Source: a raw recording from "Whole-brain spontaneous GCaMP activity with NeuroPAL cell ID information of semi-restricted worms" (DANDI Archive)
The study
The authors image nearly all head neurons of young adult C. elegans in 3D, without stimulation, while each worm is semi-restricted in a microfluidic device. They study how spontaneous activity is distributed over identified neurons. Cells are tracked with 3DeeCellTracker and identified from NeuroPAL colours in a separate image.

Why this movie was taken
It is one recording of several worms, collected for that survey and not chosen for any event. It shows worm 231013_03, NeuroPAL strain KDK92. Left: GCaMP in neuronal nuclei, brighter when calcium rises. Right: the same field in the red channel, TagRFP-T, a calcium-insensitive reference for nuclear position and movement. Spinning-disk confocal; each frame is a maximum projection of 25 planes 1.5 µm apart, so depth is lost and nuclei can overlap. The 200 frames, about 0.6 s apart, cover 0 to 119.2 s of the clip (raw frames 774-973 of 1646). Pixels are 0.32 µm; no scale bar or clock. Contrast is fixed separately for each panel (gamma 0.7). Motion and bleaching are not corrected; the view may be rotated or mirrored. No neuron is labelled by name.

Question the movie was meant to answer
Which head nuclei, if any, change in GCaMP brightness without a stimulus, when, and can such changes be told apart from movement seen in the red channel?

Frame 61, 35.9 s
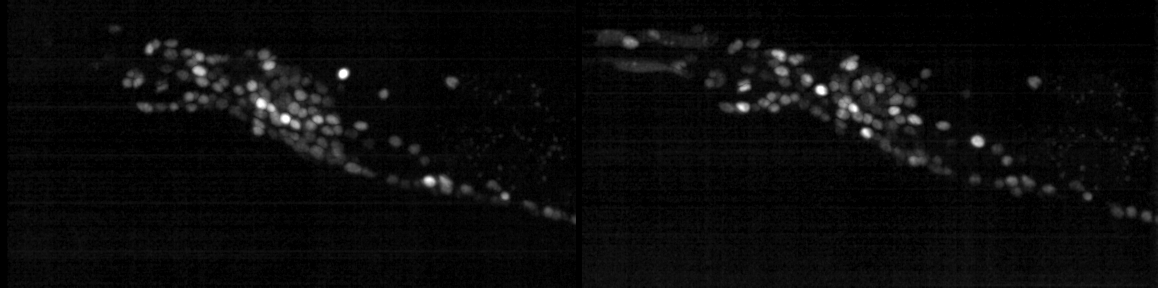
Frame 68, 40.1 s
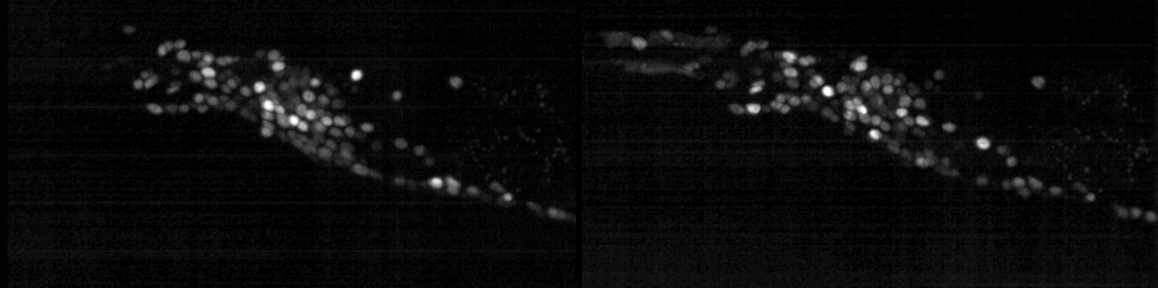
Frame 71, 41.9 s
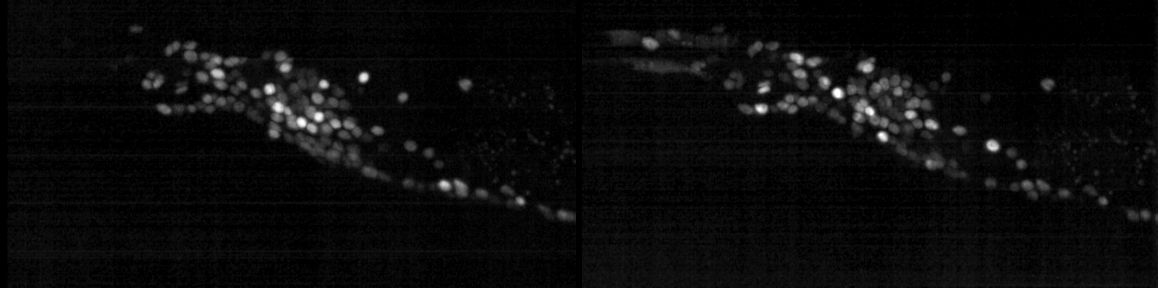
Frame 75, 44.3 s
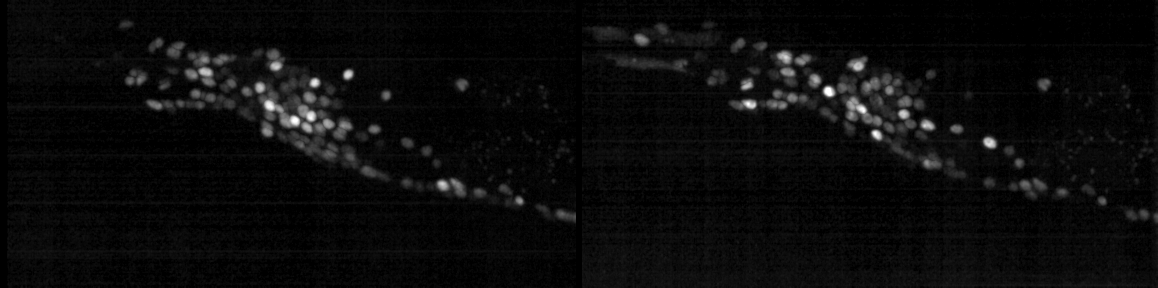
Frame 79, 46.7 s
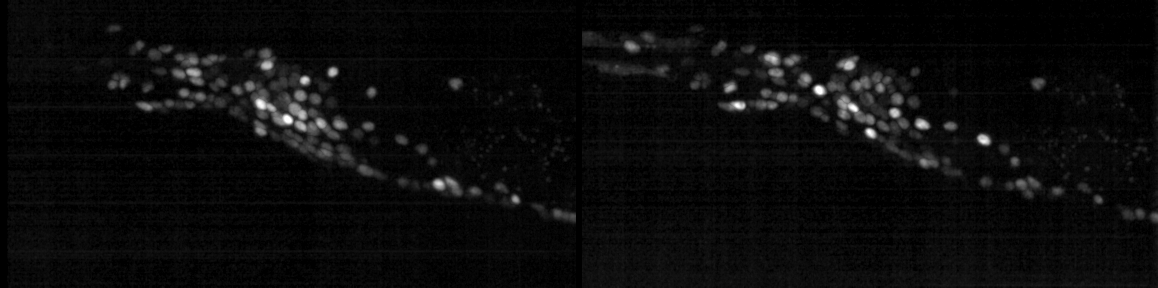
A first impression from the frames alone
A lasting switch between two opposed neuron sets, preceded by a smaller reversible version. Seen: during the 34-46 s retraction, the front-edge, middle and compact dorsal neurons rise while the bright ventral-file cell and ring-side cells dip, and both changes reverse. At the larger retraction from about 59 s, the middle pair and several anterior-ganglion cells switch on while the initially bright set runs down. That set stays low at 119 s, although the head is back near its early position. Established: forward- and reverse-active neurons oppose each other in immobilized worms. Inference: the first episode may be a failed transition and the second a completed one, with hysteresis between posture and neural state. Membership differs (the front-edge cell joins only the first), so it is not one program at two strengths.

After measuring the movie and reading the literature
Small and large neural switches in one worm
When the worm's head pulled back for the second and longer time, seven nerve cells that had been brighter dimmed and were still dim after the head returned, while other cells lit up one after another and mostly faded again.

What cannot be tested comes first: no neuron is named, and only 200 of 1646 raw frames are available, so recovery of the dark cells, and any dependence on history, rests on one pair of episodes.

What survives is a lasting fall in a small group. After aligning frames from the red reference, 9 of 78 well-registered nuclei end at least two-fold lower in green/red than at the same posture earlier. Two of these (20, 27) were merely still fading from the first episode, leaving 7 of 78; 42 of 78 are within 25%. Matched pairs within the first 100 frames gave 1.2 lower nuclei on average, although over shorter gaps. Red of the measured fall cells loses only 5-22%, so bleaching is at most a minor part.

The story around it is weaker than first written. Corrected for red, only 2 of the 7 fall cells (53, 87) dip by 20% or more in the first retraction, and only 53 recovers appreciably. Several of the same cells dip equally near 20 s, when the head advances. Nor do two sets trade places for good: of 27 nuclei that rise in the second episode, 18 are back near their earlier ratio by the end; the 3 of 78 that are two-fold higher at matched posture do not exceed the background of 2.8. Membership also overlaps more than claimed: 10 of 13 first-episode risers rise again. The front-edge cell (27) is one of them, relighting at 82.7 s over its own red nucleus, while a neighbour was lit from about 62 to 80 s.

The simplest reading is a short and a long excursion of the forward/reverse antagonism. PC1 carries 55% of variance, with 23 cells against 12. That retraction is a reversal, and that one set suppresses the other, is inferred. The nearest paper opened, PMC7014571, reports opposed command sets reaching the ventral cord; PMC8439659 reports neurons that join only some reversals. What is left as new is one worm's difference at matched posture and the late return of two cells.

Hysteresis is not shown. Cell 57 was still 1.6 times its matched earlier level at the end: the neural episode had not finished. A small episode before a lasting switch was found in 0 of 5 other movies; opposed sets were clear in 3 of 5, and large differences at matched posture in 1 of 5, from 30 pairs.

The maximum projection could merge neighbouring nuclei, and red rises with green in 27, 20 and especially 52 (about 45%), so single-cell amplitudes are uncertain. It is unlikely to produce the several-fold falls in 53 and 87, whose red is nearly steady. Excerpting could well produce the word 'lasting': the clip stops before any recovery could be seen.

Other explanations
1) Unrelated slow decline of tonically bright cells, coinciding with the retraction. For: drift in the first 59 s; only 2 of 7 dip clearly in the first episode; dips at 20 s without retraction. Against: steepening from about 60 s (8-12x in three cells, 3x in a fourth). About 12%.
2) Failed then completed transition with true hysteresis (the first reader). For: 7 of 78 low at matched posture. Against: n=1; opposition in the first episode is weak and poorly reversed; 10 of 13 risers are shared; 18 of 27 second risers return; 57 still raised at the end; 0 of 5 other movies. About 8%.
3) Bleaching or loss of depth. For: green drifts faster than red on average (medians x0.90 against x0.95). Against: red of the fall cells falls 5-22% only, 42 of 78 nuclei within 25% at matched posture. About 5%.
4) Projection overlap or registration error. For: dim nuclei 36, 37, 5, 21 have failed red traces and are excluded; red rises with green in 27 and 20 (about 15-20%) and 52 (about 45%), showing bleed-through or focus change. Against: red otherwise steady, unwarped frames agree. About 5%.

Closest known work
Nearest: PMC7014571 (opened, passages). In immobilized worms forward-active neurons correlate with each other and oppose reverse-active ones; the signal reaches the ventral cord; AVA falls are always coupled to SMDV or SMDD rises. Same: opposed sets including a ventral-file cell, succession of cells. Differs: named neurons, many cycles, no matched-posture test. Left as new: only one worm's matched-posture difference and the late return of cells 27 and 20.
PMC8439659 (opened, passages): some neurons contribute to some reversals and not others. Same: partial membership. Differs: freely moving, decoding.
PMC8570696 (opened, passages): short and long reversals; RIM tyramine inhibits AVB and extends reversals. Differs: genetics and behaviour.
PMC6624016 (opened, passages): global activity follows alternative loops, deterministic where separated. Differs: model on immobilized data.
PMC11326294 (opened, passages): neural sequences during reversal-turns. Differs: freely moving, odor navigation.
PMC13661047 (opened, passages): AVA and RME clusters anticorrelated and long-lasting. Differs: stimulus experiment.

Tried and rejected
Fixed regions were not used because the ganglion moves up to 37 px. Nuclei whose red signal failed (36, 37, 5) or is doubtful (21) were dropped from the argument. A tracking jump at the front edge was tested on unwarped frames and rejected: two nuclei are visible. PC1 against head position in the other movies gave no consistent lag or sign. Ratio retest of the first-episode dip went against a set-wide opposition. Clipping: cell 59 has 64% of central pixels clipped early, so its early dips are underestimated. Literature searches for hysteresis or bistability of these states found no direct report. Not possible here: 3D traces, neuron names, the other 1446 raw frames.

